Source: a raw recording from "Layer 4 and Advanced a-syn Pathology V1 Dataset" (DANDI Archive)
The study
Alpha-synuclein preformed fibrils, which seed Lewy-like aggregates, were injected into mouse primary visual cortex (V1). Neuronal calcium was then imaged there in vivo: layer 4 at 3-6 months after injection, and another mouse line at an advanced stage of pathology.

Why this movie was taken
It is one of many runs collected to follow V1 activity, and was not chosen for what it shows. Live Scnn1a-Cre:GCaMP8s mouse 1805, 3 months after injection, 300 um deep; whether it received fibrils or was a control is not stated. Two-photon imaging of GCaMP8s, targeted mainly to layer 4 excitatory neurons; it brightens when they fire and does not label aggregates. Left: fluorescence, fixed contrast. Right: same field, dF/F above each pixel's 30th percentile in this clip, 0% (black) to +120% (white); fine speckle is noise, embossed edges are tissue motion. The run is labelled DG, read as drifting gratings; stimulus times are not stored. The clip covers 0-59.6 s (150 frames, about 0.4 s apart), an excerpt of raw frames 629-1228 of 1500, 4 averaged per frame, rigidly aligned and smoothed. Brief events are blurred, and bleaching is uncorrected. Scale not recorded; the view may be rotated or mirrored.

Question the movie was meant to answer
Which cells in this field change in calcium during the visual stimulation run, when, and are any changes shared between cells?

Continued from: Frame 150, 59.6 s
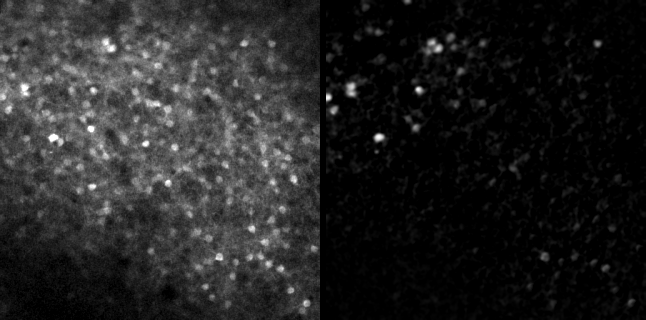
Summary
Layer 4 excitatory neurons receive thalamic and local input. When they spike, calcium enters and GCaMP8s brightens, so sustained signals imply repeated firing. Activity was sparse early and passed between scattered neurons, mostly with staggered onsets. A corner neuron rose from 13.2 s, stayed bright for over 15 s, faded by 36.4 s and jumped back at 37.2 s; its neighbours followed different time courses. The number of raised somata grew through the clip, from about ten at a time early, and fewer from 10 to 20 s, to more than twenty-five after 40 s. Peaks came at about 32.0, 43.2, 47.6-48.4 and 55.2 s, each with about 35-40 somata, and after 37 s most lay in the quarter of the field around the corner group. Neuropil rose in brief steps without a clear rhythm, sometimes field-wide (16.0, 18.8, 22.4, 26.4, 31 s) and sometimes in one region only (7.6, 37.2, 41.2 s). The tissue was steady through most of these, including 16.0, 18.8, 22.4, 37.2 and 41.2 s, but slid sideways near 26.4, 29.2, 32.4, 44.4 and 52-55 s.

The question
The movie answers this partly. It shows well which cells changed and when: the corner neuron (14.4 s, with neighbours at 19.2 s), one marginal neuron bright to 43.2 s, a mid-field neuron from 46.4 s, and the margin and upper groups at 59.6 s. Single bright cells that also brighten in raw fluorescence are the most secure. Some changes were shared, at 18.8-19.2, 35.6, 37.2, 43.2, 48.0 and 54.8 s, but members differed in strength and duration, and no population-wide somatic response appeared. Even field-wide dimming, as at 18.0 and 57.2 s, could include a general brightness change. Without stimulus times, no response can be assigned to a grating, and unstated treatment rules out conclusions about fibrils.

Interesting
1. The corner neuron stayed bright far longer than GCaMP8s decay allows. Sustained spiking is likely, but impaired calcium clearance is possible. Its fade by 36.4 s and one-step return with the local volley at 37.2 s argue against slow drift of an edge cell into view. I am fairly confident that the elevation is real. Unaveraged traces and targeted electrical recording would test this, and later aggregate staining of matched cells could check any link to pathology.

2. Neuropil often rose without comparable somatic recruitment, notably at 16.0 and 22.4 s. This could be subthreshold or arousal-linked input to dendrites and axons. The tissue did not shift at these times, and the later regional volleys cannot come from a uniform brightness change, so I am moderately confident that part of the signal is calcium. Similar field-wide steps occur in a spontaneous run from another mouse in this dataset, so gratings are not required for them. A calcium-independent second fluorophore, with pupil and running records, would help to identify the cause.

3. Activity became regional: at 41.6 s, 19 of 25 raised somata lay in one quarter of the field, and neighbours there were still active together at 59.6 s. This suggests local shared input or similar tuning. I am fairly confident of the overlap but not its cause. Correlations against distance, after neuropil subtraction and over many timed grating trials, would test for repeated co-activation and co-tuning.

